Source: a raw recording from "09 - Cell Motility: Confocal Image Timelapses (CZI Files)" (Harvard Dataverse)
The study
Cells with a constitutive red reporter were imaged in hydrogels (3D culture inferred) in three conditions: Control, Stiff and CondMed (inferred: untreated, gel stiffening, conditioned medium). Each has three gels and three fields per gel, in four sessions. Species, cell type, gel composition, treatment timing and dose are not stated.

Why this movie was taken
One of many recordings made to track cell motility; not chosen for any event. CondMed, gel 1, field 1; live confocal, 10x/0.30. Both panels show the same 639 µm field (1.07 µm/pixel). Left: red reporter in grey, maximum projection of 27 planes (nominal step 5.67 µm), so depth is lost. Right: the same signal in red over brightfield (middle plane only), used by the authors to track gel drift. 10 frames, 1 h apart, labelled hours 15-24; hour 0 is undefined. Fluorescence is smoothed, gamma 0.65, and the brightest parts saturate. Drift in xy and focus is uncorrected: motion shared by the whole field is gel or stage drift, and brightness can change as cells enter or leave the imaged depth. Lack of red does not mean lack of reporter. Large round brightfield outlines are unidentified.

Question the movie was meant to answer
Do the cells move or change shape over these hours, and how much, once shared drift is discounted?

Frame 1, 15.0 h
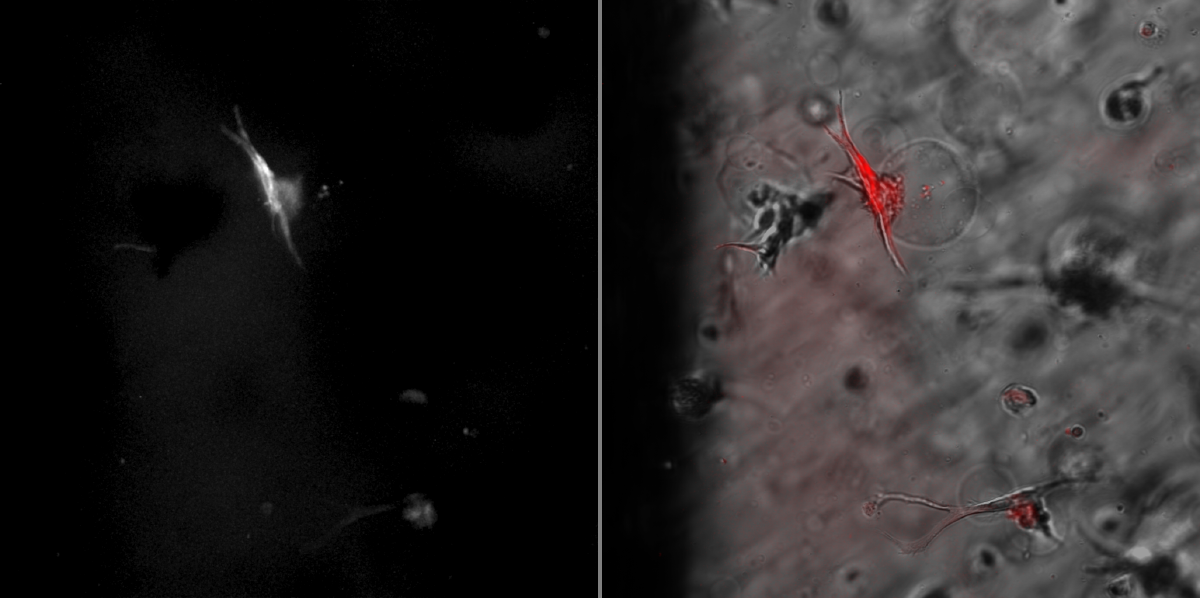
The system is a sparse population of reporter-expressing cells, apparently embedded in a hydrogel and exposed to conditioned medium, whose secreted factors could alter motility. In other 3D gels, elongated cells push out actin-based protrusions, grip the matrix through adhesions such as integrins, and pull the body forward with actomyosin. A dense mesh must also be loosened, often by proteases, or squeezed through, so protrusions can extend and retract without the cell travelling. The test is whether cell bodies or tips move relative to their surroundings.

At 15 h the cells are already in different states. The brightest one is spread and polarised: a spindle about 190 µm long, forked at one end and tapering at the other, with short side processes and a dimmer, granular lobe facing a large round outline. This shape suggests established adhesion and tension, but not a direction of travel. Reporter-positive specks inside that outline may be shed fragments or debris. A second cell lower in the field combines a compact, granular body with long, thin processes, while a nearby reporter-positive cell is rounded, perhaps unspread or unhealthy. The dark, branched mass beside the spindle is largely reporter-negative, though a labelled process emerges at its edge; it may be blocking light. One frame cannot show motility.

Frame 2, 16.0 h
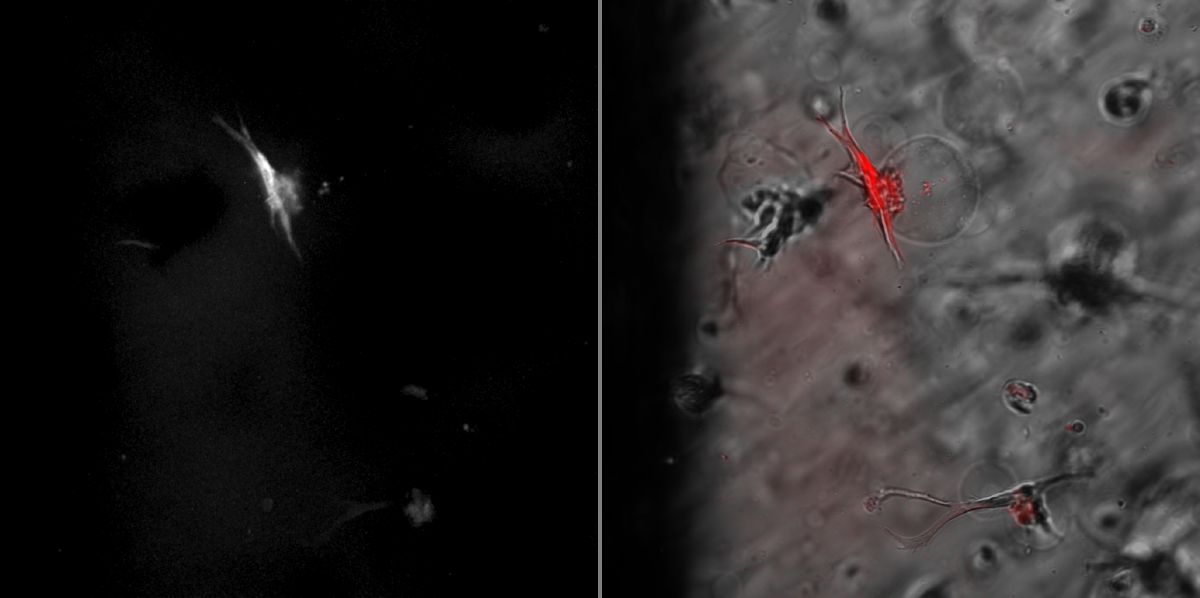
The spindle cell is remodelling its ends while its body holds position. Nearby gel landmarks all shift by about 5 µm, so shared drift accounts for the apparent movement of the cell body. Beyond that drift, one arm of the forked end reaches roughly 10-15 µm farther, while the opposite tapered tip draws back by several micrometres. The other fork arm stays in place but carries less reporter signal, which could reflect thinning, a shift of cytoplasm or a change of depth. Actin-driven extension at one end and actomyosin-driven retraction at the other would probably explain this, and it could precede migration, but the cell may only be probing the gel. The granular lobe still faces the large round outline.

The rounded reporter-positive cell changes its internal contour without clearly moving or spreading. A dark, unlabelled cell toward the upper edge seems to lose its short projection; retraction is possible, but so is a focus change. The lower branched cell keeps its main processes.

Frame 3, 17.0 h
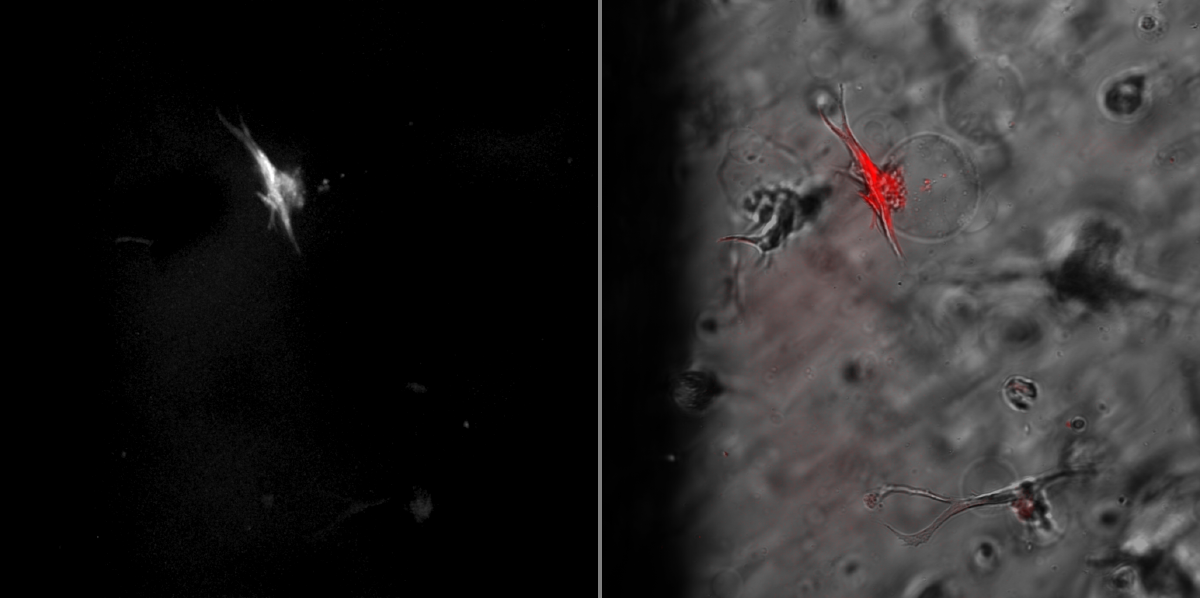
The spindle cell is still reshaping its edges without moving its body. Once the shared drift of about 4 µm is removed, its tapered tip stays put, so the retraction seen in the previous hour has paused. A side process on the flank near that tip now stands out more clearly, and the reporter-brighter fork arm sits about 5 µm closer to the body axis, perhaps drawn back or swung inward. The other arm keeps its reach. Small local changes around a fixed body fit actin-driven probing, with the remaining adhesions holding the cell under tension, better than they fit migration.

The large, dark, long-armed cell keeps its position and processes, but its body appears darker and fuller toward the rounded knob beside it. It may be changing shape, though it is out of focus and other blurred objects also change. The lower branched cell dims but keeps its body and main arms. The haze and the rounded cell dim as well, so this need not mean reporter loss.

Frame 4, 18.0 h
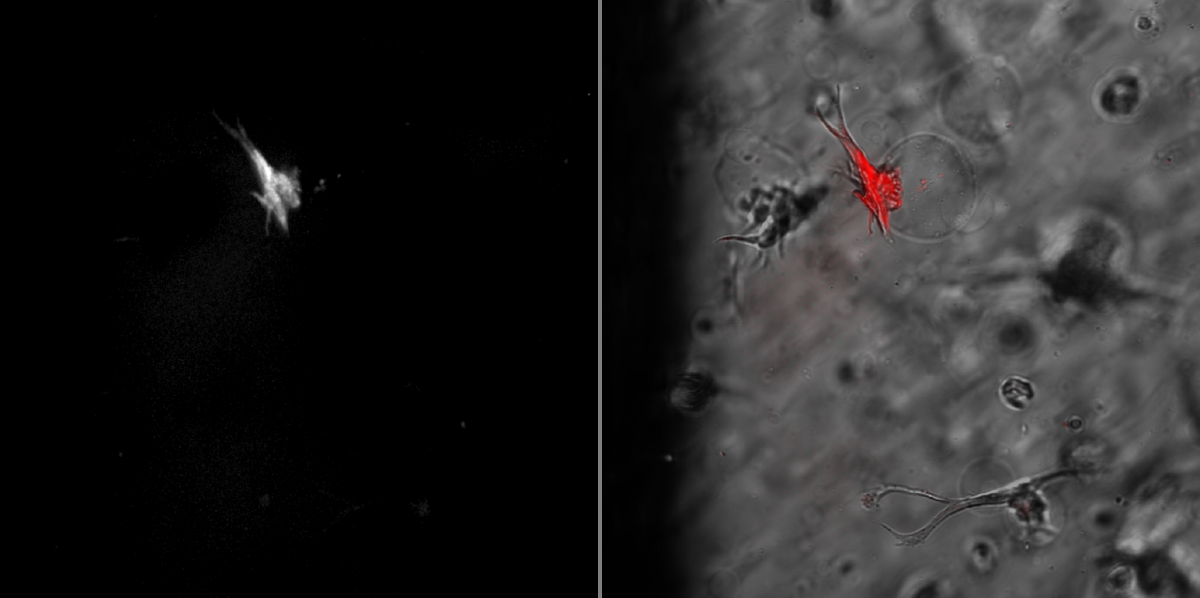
The spindle cell resumes retracting its tapered end, this time much farther. After removing a shared drift of about 4 µm, that tip sits roughly 20 µm closer to the body than an hour ago, both in reporter signal and in the cell outline, so dimming alone cannot explain it. Weakened adhesions at the tip, followed by actomyosin contraction, would probably do this. The cytoplasm seems to be drawn inward, because the part of the granular lobe nearest the retracting end looks fuller.

The short flank process beside that end persists and reaches perhaps 5 µm farther, so the cell is not simply collapsing there. A longer flank process facing the dark branched mass, sharp at 15 and 16 h, has faded to a stub, through withdrawal or a change of focus. The forked end and the body stay in place relative to the large round outline. Pulling in one end without a matching advance at the other shortens the cell but is not yet migration.

The lower branched cell keeps its arms but loses most of its reporter signal within the hour, and the rounded cell loses nearly all of its own, while both outlines persist. The labelled process on the dark mass and the haze dim at the same time. A loss shared by separate objects points to how light is collected rather than to each cell losing reporter or dying.

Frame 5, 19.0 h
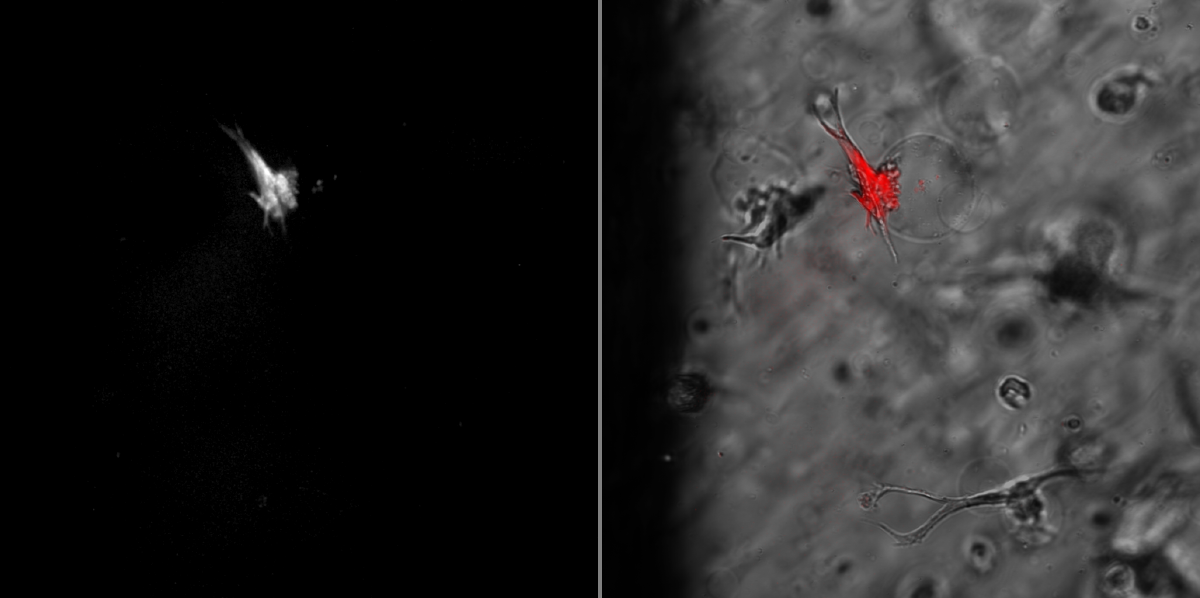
The spindle cell is rebuilding its tapered end rather than continuing to shorten. Beyond a shared drift of about 3 µm, a straight process now reaches roughly 25 µm past the tip seen an hour ago, while the body stays put. It carries little reporter, and the reporter-rich cytoplasm does not follow it outward. It runs along the old line and ends within about 5 µm of where the tip sat at 17 h. An actin-driven protrusion re-using the path the cell had already opened would fit this, but so would a tether left by the earlier retraction that has only now come into focus. Either way, the end regains old ground rather than exploring new gel.

The fork arms remain in outline, although reporter draws back by about 20 µm along one of them, and the granular lobe keeps its position and its beaded edge.

The dark cell toward the upper edge again shows a projection, about 25-35 µm long, while the halo around its body looks unchanged. That favours renewed probing over refocusing. The long-armed cell's knob looks more distinct from its body, weakening the earlier suggestion that it was filling out. The lower branched cell keeps its arms, although almost none of its reporter is now visible.

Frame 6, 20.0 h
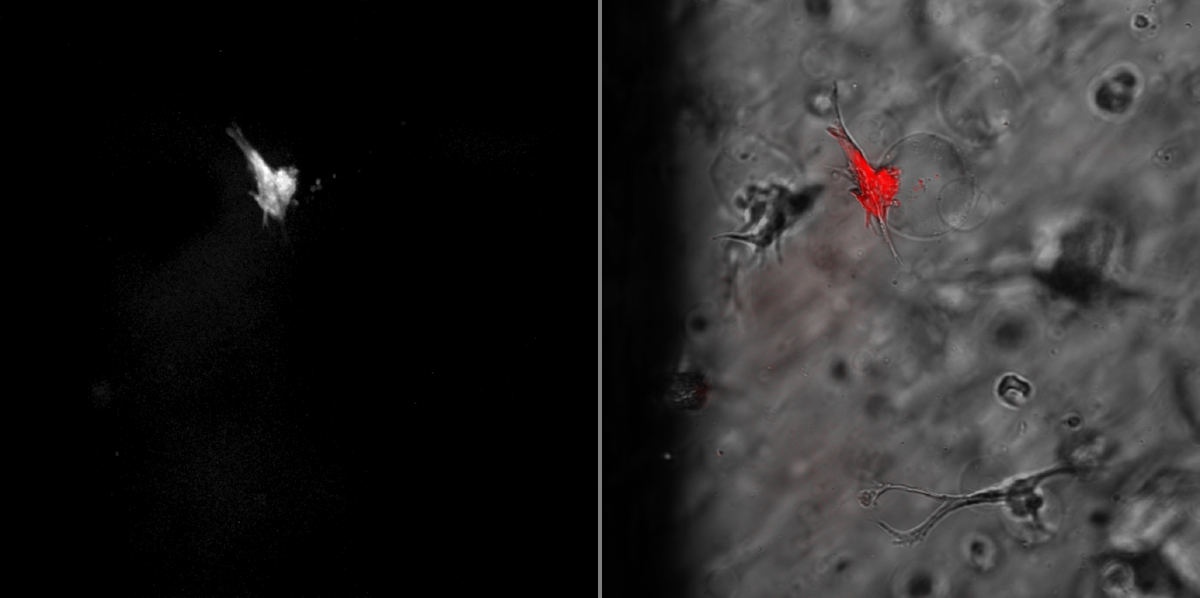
The spindle cell is now pulling in its forked end while its body holds position. Beyond a shared drift of about 2 µm, one fork arm shortens by about 30 µm in outline, away from the small round object beside which it ended, while the other thin arm keeps its reach. The lost stretch had already become poor in reporter, so the reporter edge itself moves back by less than 10 µm. Only one branch releasing suggests that its adhesions failed and actomyosin reeled it in. The granular lobe becomes fuller and smoother, so some cytoplasm probably returned to the body, although the haze also brightens. A small rounded bud now stands out at the lobe's corner nearest the tapered end.

At the opposite end, the thin process persists and reaches perhaps 5 µm farther, which favours a growing protrusion over a passive tether. The body has not followed.

The upper dark cell's projection is replaced by a rounded lobe on its body, and the halo around the cell is little changed, so real retraction is more likely than refocusing. The long-armed cell again looks darker and fuller toward its knob, but it is blurred. The lower branched cell keeps its arms. A rounded, granular cell at the dark margin of the field, beyond the branched mass, shows faint reporter on its inner side for the first time.

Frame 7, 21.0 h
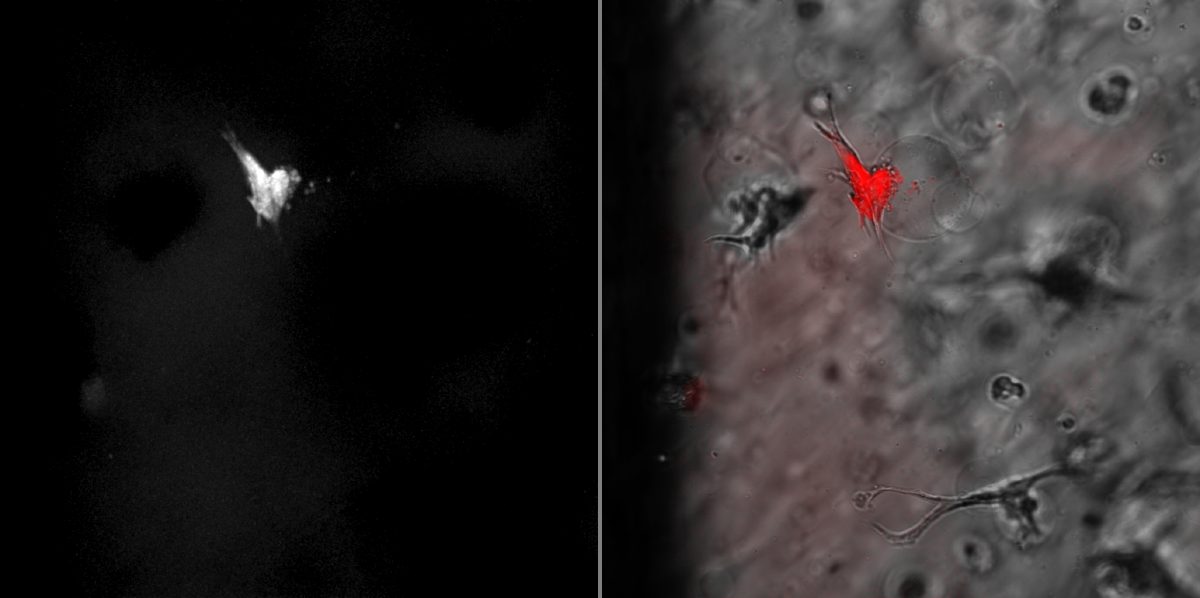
The spindle cell is redistributing its reach between the fork arms while its main body stays put. Beyond a shared drift of about 7 µm, the thin arm sits roughly 10-13 µm shorter in outline, while the arm pulled in last hour extends again by about 10-15 µm, still well short of its reach at 19 h. Little reporter follows it, so a thin new actin-driven protrusion is likely. A stretch hidden by focus at 20 h is also possible, making that earlier retraction less certain.

The granular lobe stands out more sharply from the spindle, and its edge bulges about 5-8 µm farther toward the large round outline, perhaps by local protrusion or blebbing. The opposite thin process remains, possibly slightly shorter.

The granular cell at the dark margin of the field brightens clearly, but only its inner side is lit, and the signal stops where the haze also ends. The cell's outline is larger than its lit part, so this is probably a cell being uncovered by a change in light path or imaged depth, not one switching its reporter on. The rounded cell near the lower branched cell still shows no reporter. Within the brighter haze, the dark branched mass roughly matches a shadow, supporting light blocking. The lower branched cell keeps its arms, still without visible reporter.

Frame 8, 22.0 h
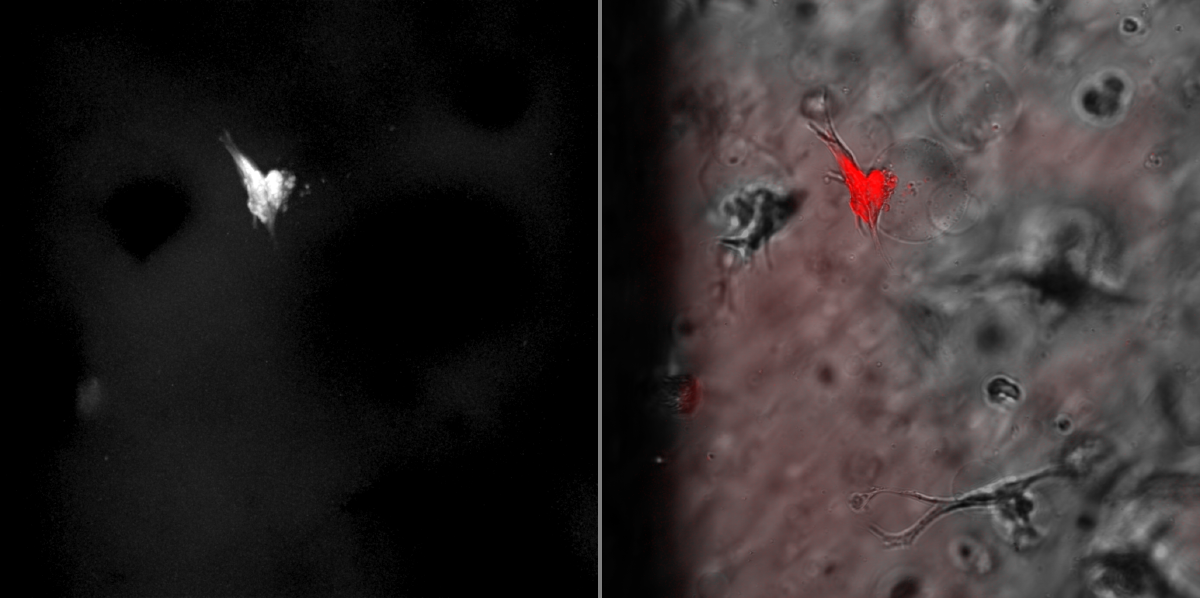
The spindle cell holds its body in place this hour and makes only small adjustments at its ends. After removing a shared drift of about 5 µm, its cleft and granular lobe keep their positions. The fork arm that re-extended last hour persists, the other arm regains roughly 5 µm of its lost reach, and the opposite thin process may reach about as much farther. These steps are near the limit of what can be trusted here, because focus also shifts. Ends staying out around a stationary body suggest balanced adhesion and tension rather than migration.

The lobe keeps its bulge toward the large round outline, with small rounded, reporter-positive buds along its edge. The one at the corner nearest the tapered end has sat in the same place since 20 h. An ordinary bleb is pulled back in once a new actin cortex forms and contracts inside it [PMC3989058], so a bud seen at the same spot for hours may be a stabilised bleb or an attached vesicle, unless blebs form there repeatedly between frames. Nothing is seen to detach.

The granular cell at the field's dark margin brightens again, as does the haze beside it. The dark branched mass no longer shows its long, clear projection, but its whole outline blurs, so defocus explains this as well as retraction does. The lower branched cell keeps its arms, again without net movement.

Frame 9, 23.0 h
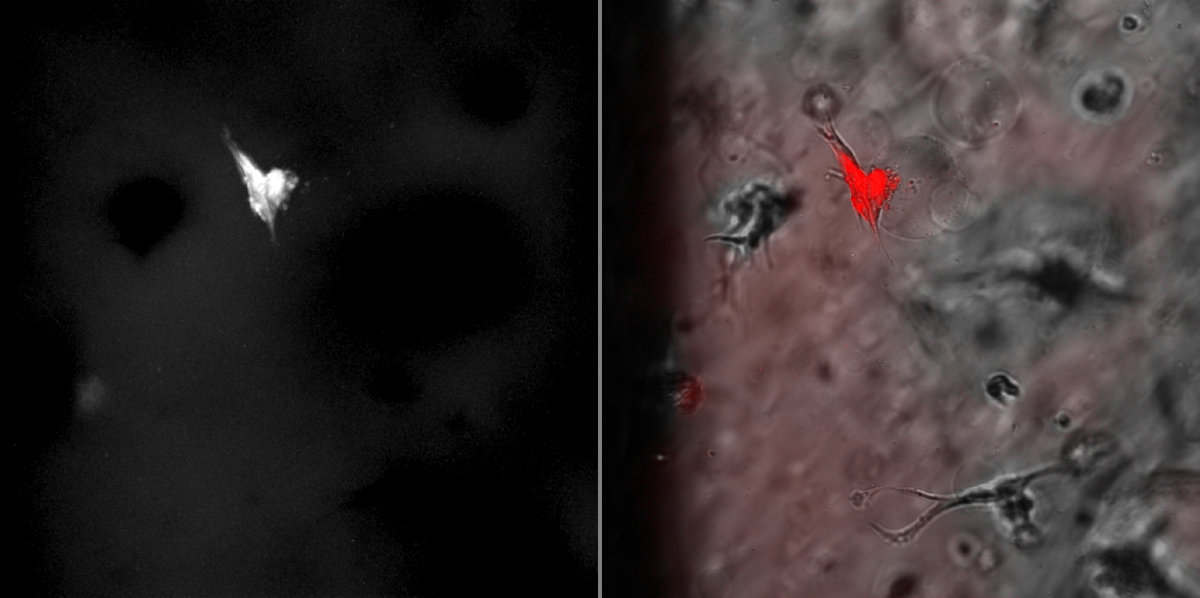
The spindle cell stays anchored while its long processes keep adjusting around a fixed body. Beyond a shared drift of about 3 µm, the opposite thin process keeps its reach and stands out more clearly. Having lasted for hours, it is probably a stably attached protrusion. The fork arm that re-extended at 21 h now ends about 15 µm closer to the body. The small round object is a poor marker for this, because it lies out of focus and has slid sideways relative to the in-focus gel over several hours, now covering the other arm's tip. Retraction is therefore uncertain. The buds along the granular lobe persist, including the one nearest the tapered end, while the separate specks fade into the brighter haze. No release is seen.

The dark branched mass again shows a sharp projection, so its disappearance at 22 h was probably defocus.

The small round cell between the long-armed and lower branched cells, which showed reporter until 17 h and now shows none, opens a cleft on one side. This deepens a lopsidedness that has built up since about 20-21 h as its granular interior became darker. Cortical reshaping, rotation or shrinkage of an unhealthy cell could explain this; it does not travel. The lower branched cell keeps its arms, and its lower lobe looks rounder, perhaps through focus.

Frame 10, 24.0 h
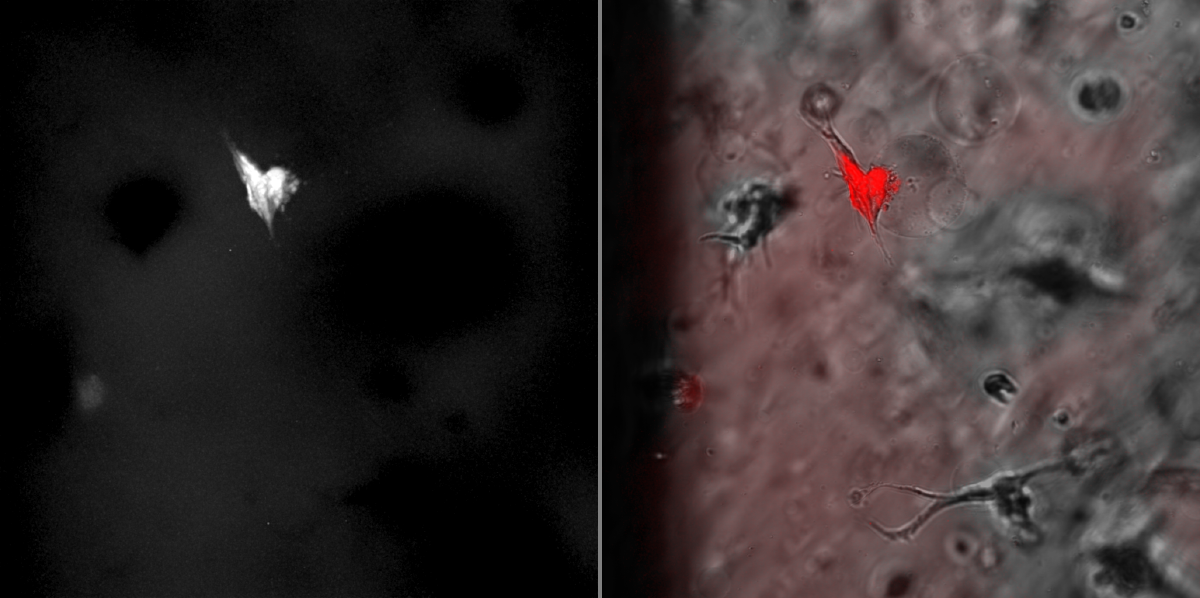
The spindle cell ends the recording still anchored: beyond a shared drift of roughly 3 µm, its body and lobe stay put and its opposite thin process keeps its reach, with its tip within a few micrometres of where it was at 15 h. A pale outline again runs about 25-30 µm beyond the stub of one fork arm, along the path that arm took before 20 h. It could be a regrown process or an old one back in focus. Over nine hours the cell exchanges reach between its ends and its body becomes shorter and broader, without clear net travel, as if adhesion and actomyosin tension stay balanced. This movie alone cannot attribute that to conditioned medium.

The upper dark cell loses the lobe on its side and is now more nearly round, its last change in a series of projections put out and drawn in. The long-armed cell may be reshaping. Its dark body tapers about 15-20 µm farther along one arm, but blur makes refocusing a serious alternative.

The small round cell that lost its reporter early stays in place and keeps its lopsided form, with a deeper cleft. Persistence supports a real contour change, though rotation could still explain it.

The lower branched cell keeps its arms. The granular object at one arm's end loses its round outline, but nearby structures also change focus, so neither contact nor remodelling is established.

